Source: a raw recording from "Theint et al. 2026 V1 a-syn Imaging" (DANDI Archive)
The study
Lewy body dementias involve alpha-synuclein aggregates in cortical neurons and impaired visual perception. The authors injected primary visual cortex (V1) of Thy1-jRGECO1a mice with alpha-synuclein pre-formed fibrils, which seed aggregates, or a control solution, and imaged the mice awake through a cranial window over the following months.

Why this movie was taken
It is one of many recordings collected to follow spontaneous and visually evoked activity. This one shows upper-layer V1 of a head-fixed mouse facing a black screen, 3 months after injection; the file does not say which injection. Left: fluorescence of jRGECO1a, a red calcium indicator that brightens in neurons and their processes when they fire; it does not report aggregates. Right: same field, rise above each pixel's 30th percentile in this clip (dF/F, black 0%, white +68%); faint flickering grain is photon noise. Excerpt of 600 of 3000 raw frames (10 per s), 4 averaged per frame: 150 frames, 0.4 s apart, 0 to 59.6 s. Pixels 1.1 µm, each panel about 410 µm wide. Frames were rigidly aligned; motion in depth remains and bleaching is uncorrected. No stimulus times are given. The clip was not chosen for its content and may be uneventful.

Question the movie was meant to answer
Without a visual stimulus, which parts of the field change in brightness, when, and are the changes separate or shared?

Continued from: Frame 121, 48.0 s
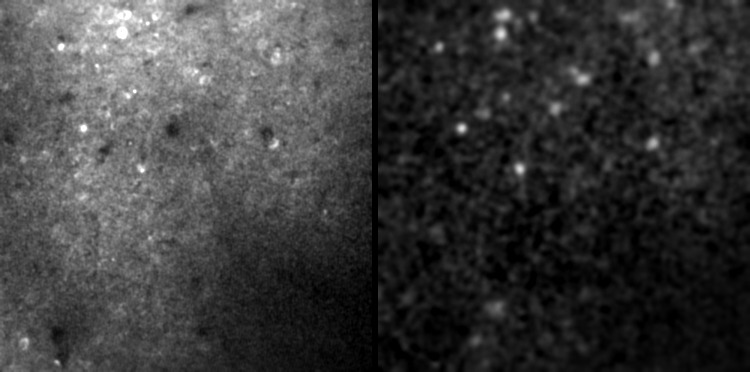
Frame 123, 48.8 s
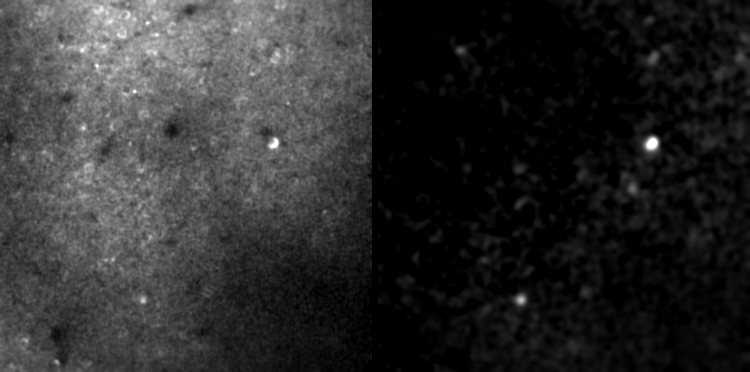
The right-half V1 neuron whose crescent of cytoplasm lies against a vessel gap, the same cell that burst at 7.6 and 22.4 s, fires strongly again while the wider rise of 48.0 s ends. It is already modestly elevated at 48.0 s, brightens sharply at 48.4 s and is by far the brightest at 48.8 s, with the gap still recognisable. A rise over successive frames against falling neuropil favours repeated spiking over refocusing, and the recurrence at one anchored site strengthens that.

Most left-half somata that rose at 48.0 s fade or vanish by 48.4 s, and neuropil there drops well below baseline by 48.8 s while the right half stays nearer it. This uneven fall suggests the tissue tilted as well as shifted, so the apparent co-activity at 48.0 s was probably partly focus, though shared input could have ended too.

An upper right ring pair stays elevated at 48.4 s and dims by 48.8 s with its outlines intact, as calcium clearance would predict. A lower left-half soma brightens in two steps and may also be firing.

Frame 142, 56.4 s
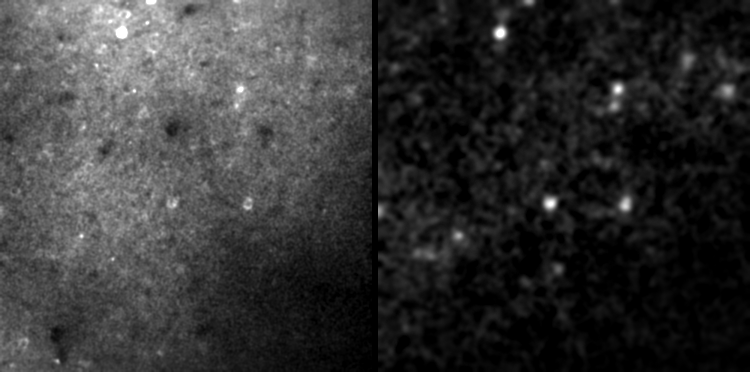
V1 first falls back to sparse, separate activity, then goes through a field-wide drop at 55.2 s, after which several cells rise in sequence. A ring-shaped cell near the top margin, the one that filled in at 48.0 s, is visible at 55.2 s without elevation, thickens at 55.6 s and is filled in and brightest at 56.0 and 56.4 s. Brightening of an outline already in view favours calcium entry over a new cell entering the plane. An upper right pair begins by 55.6 s, and two rings lower down peak only at 56.4 s. This staggered order argues against one refocusing step for all, though it could shape single cells.

At 55.2 s neuropil and somata fall below baseline together, by about 11%, while many rings stay sharp. A change of depth or reduced shared input could cause this.

Before that, a lower central soma rises over 51.6 and 52.0 s and dims at 52.4 s while neuropil stays near baseline, the firmest burst of this stretch. The crescent cell has lost its signal by 50.0 s, as clearance would predict. The corner cell is modestly elevated at 51.2 s and again later, in step with tissue depth, so firing is doubtful. A compact left-half spot behaves the same way at 51.2 and 54.0 s, while the ring soma below it is elevated at 52.0 and 54.0 s and may have fired.

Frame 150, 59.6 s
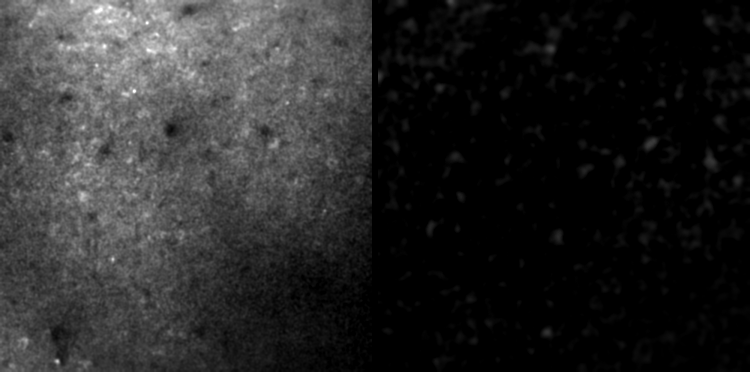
V1 ends the clip quiet, with the ring-shaped cell near the top margin completing a well-supported transient. Its soma dims at 56.8 s and is a clear ring near baseline by 57.6 and 58.0 s, as calcium clearance after a burst would predict.

The cells that rose with it also fade. The upper right pair is gone within 0.4 s, which this fast sensor allows, so neither focus nor ended firing can be preferred. The two lower rings weaken at 56.8 s and are lost by 57.6 s, which fits clearance, perhaps with a change of slice.

Neuropil stays raised through 57.6 s, then falls in steps to below baseline nearly everywhere by 59.2 s while rings near the top stay sharp, much as at 55.2 s. A recurring depth position or reduced shared input could explain this; bleaching is too slow. Against that low background one soma beside the round vessel gap, bright before at 44.4 s, flares alone at 58.8 s and is back near baseline by 59.2 s, a probable brief burst. The corner cell keeps a dim ring.

Across the clip, the firmest transients are separate, whereas shared changes remain confounded by motion.

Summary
Excitatory neurons in V1 brighten when spikes let calcium in and dim as it is cleared, while neuropil blurs many dendrites and axons together. In this awake mouse facing a black screen, most neurons stayed near baseline and a few fired at any time, mostly in turn. The firmest probable bursts were the crescent cell beside a vessel gap at 3.6 to 4.8, 7.6, 22.4 and 48.4 to 48.8 s, a left-half ring cell at 3.6, 6.0 and 12.4 to 14.4 s, another left-half cell at 35.2 to 36.8 s, the corner cell's touching neighbour at 26.8 to 27.6 and 42.0 s, a left-margin cell at 28.4 s, an upper right cell at 42.0 and 45.2 to 46.0 s, a lower central cell at 52.0 s, and a top-margin ring cell at 56.0 to 56.4 s.

The largest wider rises, about 8 to 15%, came at 1.6, 7.6, 16.4, 28.0, 41.2 and 48.0 s, and the deepest drops, about 9 to 11%, at 0.4 to 0.8, 5.2 and 55.2 s. Depth motion probably caused part of this, but visible cells also changed between frames of steady brightness. V1 ended quiet.

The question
The movie answers this partly. Scattered somata changed in brightness throughout, mostly separately. The crescent cell rose alone at 22.4 s and again as wider activity ended (48.4 to 48.8 s), the upper right cell stayed bright while neuropil fell below baseline (45.6 s), and the lower central cell rose and fell over 51.6 to 52.4 s with neuropil steady.

Some changes were shared: neuropil and many somata rose and fell together, at 7.6 to 8.0 s and 28.0 to 29.2 s for example. Whether these include neural activity is unresolved. The speed of the falls does not help, because this sensor fades by half in 0.11 to 0.18 s in anaesthetised Thy1 lines (PMC6181368). Local co-activity is best supported for the left-half pair at 31.2 s. The clip cannot show any effect of fibrils, as the injection is unknown and there is no comparison.

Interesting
1. The corner cell brightened repeatedly (10.4, 25.6 to 26.4, 29.2, 38.4 to 44.0 and 51.2 s), which looks like bursting. Yet quiet tissue far away predicts its brightness (correlation 0.80; typically about 0.25 for other active spots), so it mostly tracks depth. Small additions near 40.0 and 42.4 s may be spikes. I am confident of the link to depth and less sure how much firing hides in it. Volumetric imaging or targeted electrical recording could test it.

2. The brain visibly moved at 40.4 s, when the frame smeared, and a wider rise followed at 40.8 to 41.2 s. In V1 of running mice, depth shifts of several micrometres change brightness by themselves (PMC7318612), and in darkness most excitatory neurons respond little to running (PMC5030095). A motion share is therefore likely; its link to behaviour is a guess. Pupil, face and running measurements, with a calcium-insensitive fluorophore in the same cells, would separate the two.

3. Puncta much smaller than somata stay bright in frames from 0.0 to 59.6 s without clear transients, and a compact spot about 7 µm across brightens with depth. Other work finds jRGECO1a accumulating in LAMP-1-positive lysosomes (PMC4846379), also in Thy1 lines (PMC6181368); lipofuscin is another option. Their persistence is clear, their identity is not, and they should not be read as aggregates. Spectral imaging, with later staining for LAMP1 and phosphorylated alpha-synuclein, could identify them.

